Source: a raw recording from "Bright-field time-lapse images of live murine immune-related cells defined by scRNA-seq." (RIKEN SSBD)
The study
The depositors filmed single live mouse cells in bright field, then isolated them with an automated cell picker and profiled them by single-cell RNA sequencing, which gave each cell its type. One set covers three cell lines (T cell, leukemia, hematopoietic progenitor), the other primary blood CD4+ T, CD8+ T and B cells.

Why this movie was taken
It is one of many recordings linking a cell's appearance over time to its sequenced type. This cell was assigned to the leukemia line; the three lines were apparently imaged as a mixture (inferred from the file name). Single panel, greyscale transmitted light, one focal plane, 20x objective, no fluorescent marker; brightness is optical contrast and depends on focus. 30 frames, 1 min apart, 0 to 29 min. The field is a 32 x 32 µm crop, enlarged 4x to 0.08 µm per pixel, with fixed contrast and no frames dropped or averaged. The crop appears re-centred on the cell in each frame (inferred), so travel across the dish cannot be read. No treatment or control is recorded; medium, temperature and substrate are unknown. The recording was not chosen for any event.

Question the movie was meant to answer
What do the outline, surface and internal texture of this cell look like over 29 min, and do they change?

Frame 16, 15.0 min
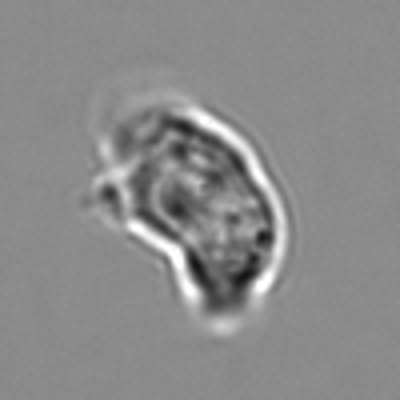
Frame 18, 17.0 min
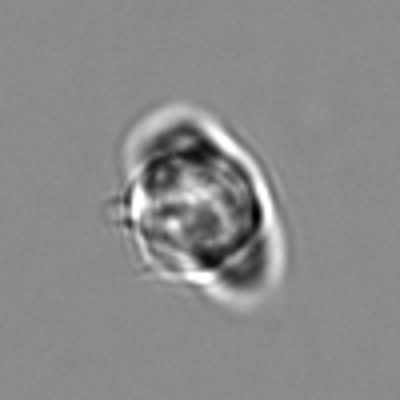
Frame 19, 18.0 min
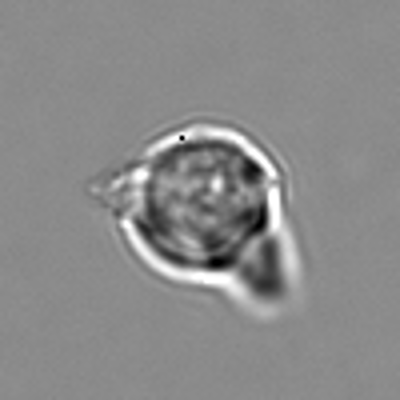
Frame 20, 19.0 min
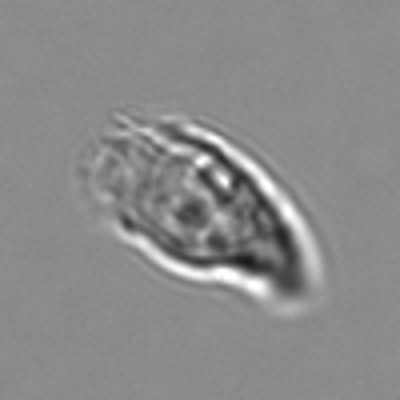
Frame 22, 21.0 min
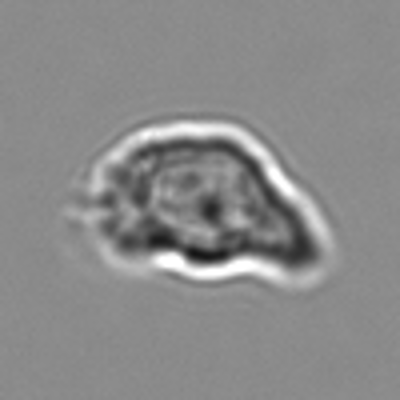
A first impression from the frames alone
Abrupt switch from pivoting in place to sustained one-way travel when the held rear lets go. Measurements in my notes against the stationary background give about 5 µm net displacement from 0 to 15 min, then about 66 µm net from 15 to 29 min with one lasting front-rear axis. The change follows the elbow at 15 min, and the rear jumps about 9 µm in the next minute. A diffuse background speck near the cell at 22-23 min reappears behind it at 27 min, roughly where the measured travel predicts, so the run is probably not a cropping error. Rho-driven uropod release is known in other leukocytes; here adhesion and myosin are inferred. A further possibility is that a cell freed from one adhesion is carried by fluid flow, with its lobe and trailing strand drawn out as a tether. No recorded stimulus explains the timing.

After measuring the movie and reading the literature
Wandering leukemia cell sets off on a run
One of four mouse leukemia cells examined moved back and forth for about 13 to 15 minutes and then travelled about 65 micrometres mostly one way, but the movie does not show that letting go of a stuck rear end caused the change.

A leukocyte in culture can look busy and go nowhere, then polarise and travel. One of the four leukemia-line cells examined does this here. The question was whether the run is real and whether release of a stuck rear began it.

What counts against the release story comes first. The cell's direction became persistent at about 12-13 min, before the rear jump at 15-16 min. The front gained 9.4 µm and the rear 3.4 µm from 12 to 15 min. No point is held through the first half more than chance would give. A 12.5 µm retraction at 2-3 min started no run. Adhesion, flow and stage position cannot be tested in this crop.

In favour, the rear is nearly still at 13-15 min while the cell stretches to 21 µm, then moves 10 µm in a minute, although the front moves 8 µm in that same minute. Across four cells, 7 of 14 large retractions precede straight travel, four of them in a cell already running. Both events that follow measurable wandering do so, but one is in a movie where the crop cuts the cell.

The run itself is real in the image frame. Registration uses 101 of 110 frame pairs with a worst residual of 0.7 pixel, and dust positions agree. Net displacement is 5.1 µm in 15 min, then 65.5 µm in 14; path lengths are 56 and 77 µm. Speed did not rise significantly (p = 0.14); direction did become consistent, with mean cosine going from -0.32 to 0.77, beyond a homogeneous persistent walk (p <= 0.0005). A displacement changepoint alone is not beyond such a walk, and the cosine test was chosen afterwards. A second leukemia cell switches in reverse, running 107 µm and stalling, so 2 of 4 cells change state.

Could processing produce this? Re-centring hides travel but is undone by registration. Enlargement and fixed contrast cannot create it. The reference texture and specks recur in other plates' movies, so they belong to the optics: stage drift or flow would look like travel. One-minute sampling also hides the order of events within a step.

Best explanation, inferred: spontaneous intermittent amoeboid crawling, with re-polarisation and front extension, a lagging rear, then a persistent run. A ragged leading side, pauses, a turn and a strand on the past path favour it over flow.

No source paper was found. Mode switching in single dendritic cells (PMC10110959) and pivoting versus walking in B cells (PMC5895587) are in print. What remains new is one more cell type, not a mechanism.

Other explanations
1. Release of an adherent rear triggers the run (about 15%). For: the rear is nearly still at 13-15 min while the cell lengthens, then jumps. Of 14 one-minute retractions >=9.5 µm in 4 leukemia cells, 7 precede a straight 8 min (straightness >=0.85; 4 of these in a cell already running); the 2 events that follow a measurable non-straight 8 min are both followed by one (this cell at 15-17 min; plate12_55 at 13-14 min, 22.6 µm, where a strand-bearing tail comes free). But in plate12_55 the crop cuts the cell in some earlier frames, so its 'before' value and retraction size are unreliable, and its following travel is slower. Against: persistence and the front changed first; no held point beyond chance; the 2-3 min retraction started no run.
2. Carried by flow, with or without a tether (about 10%). For: smooth trailing lobe and strand; front and rear steps correlate at 0.83. Against: ragged leading side, pauses, turning path, no visible strand until about 25 min. Different headings in other cells are weak evidence, being on other plates. Neighbours or free debris are needed and absent from the crop.
3. Stage or plate drift (about 5%). The reference is fixed to the optics, so this method is blind to it. Against: front and rear move unequally, pauses under 1 µm, 5 µm net in the first 15 min. Not testable without stage data.
4. Cropping or registration error: excluded for image-frame motion.
5. One unchanging persistent random walk: disfavoured by the cosine test (p <= 0.0005), not by the displacement changepoint.

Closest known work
Nearest for the switch: PMC10110959 (opened at passages). Single mouse dendritic cells switch among slow-diffusive, slow-persistent and fast-persistent modes, including slow-diffusive to fast-persistent. Differs: cell type, long tracks and many cells. Left as new: only that a cell assigned to a mouse leukemia line does something similar, with its shape visible.
Nearest for the mechanism: PMC5895587 (opened at passages), B cells with large sustained matrix attachment protrude but barely displace, those with dynamic patches walk. Differs: human JY line, adhesion imaged, contrasts between cells rather than a timed change in one cell, in what I read.
PMC8880896 (opened at passages): a lymphocyte model gives pivoting with strong adhesion, stepping/sliding with weaker. Differs: simulation.
PMC5747518 (opened at passages): spontaneous T-cell pauses and stop-and-go motility linked to Orai1 calcium. Differs: T cells, pauses rather than a long stall.
PMC3808352 (not opened, abstract): RhoA-dependent uropod retraction in neutrophils; a mechanism this movie cannot test.
PMC7010256 (not opened, abstract): some primary CLL cells polarise spontaneously in culture.

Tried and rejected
Dust speck as a dish landmark: rejected, it belongs to the optics. Held-point test by outline overlap: no more than chance. Trailing strand as a drift control: y about 59-63 px on the past path, far end hidden by the crop, inconclusive. Lag correlation, front before rear: inconsistent. T-cell movies: one is a touching pair with two unconstrained intervals, the other fails at 11 intervals. Crop-edge check on masks reported no contact, but plate12_55 is visibly cut in some frames, so that check is unreliable for that movie. View at gain 3 saturated the background. My earlier conclusion that no discrete switch was needed rested on the changepoint alone and is withdrawn after a check.

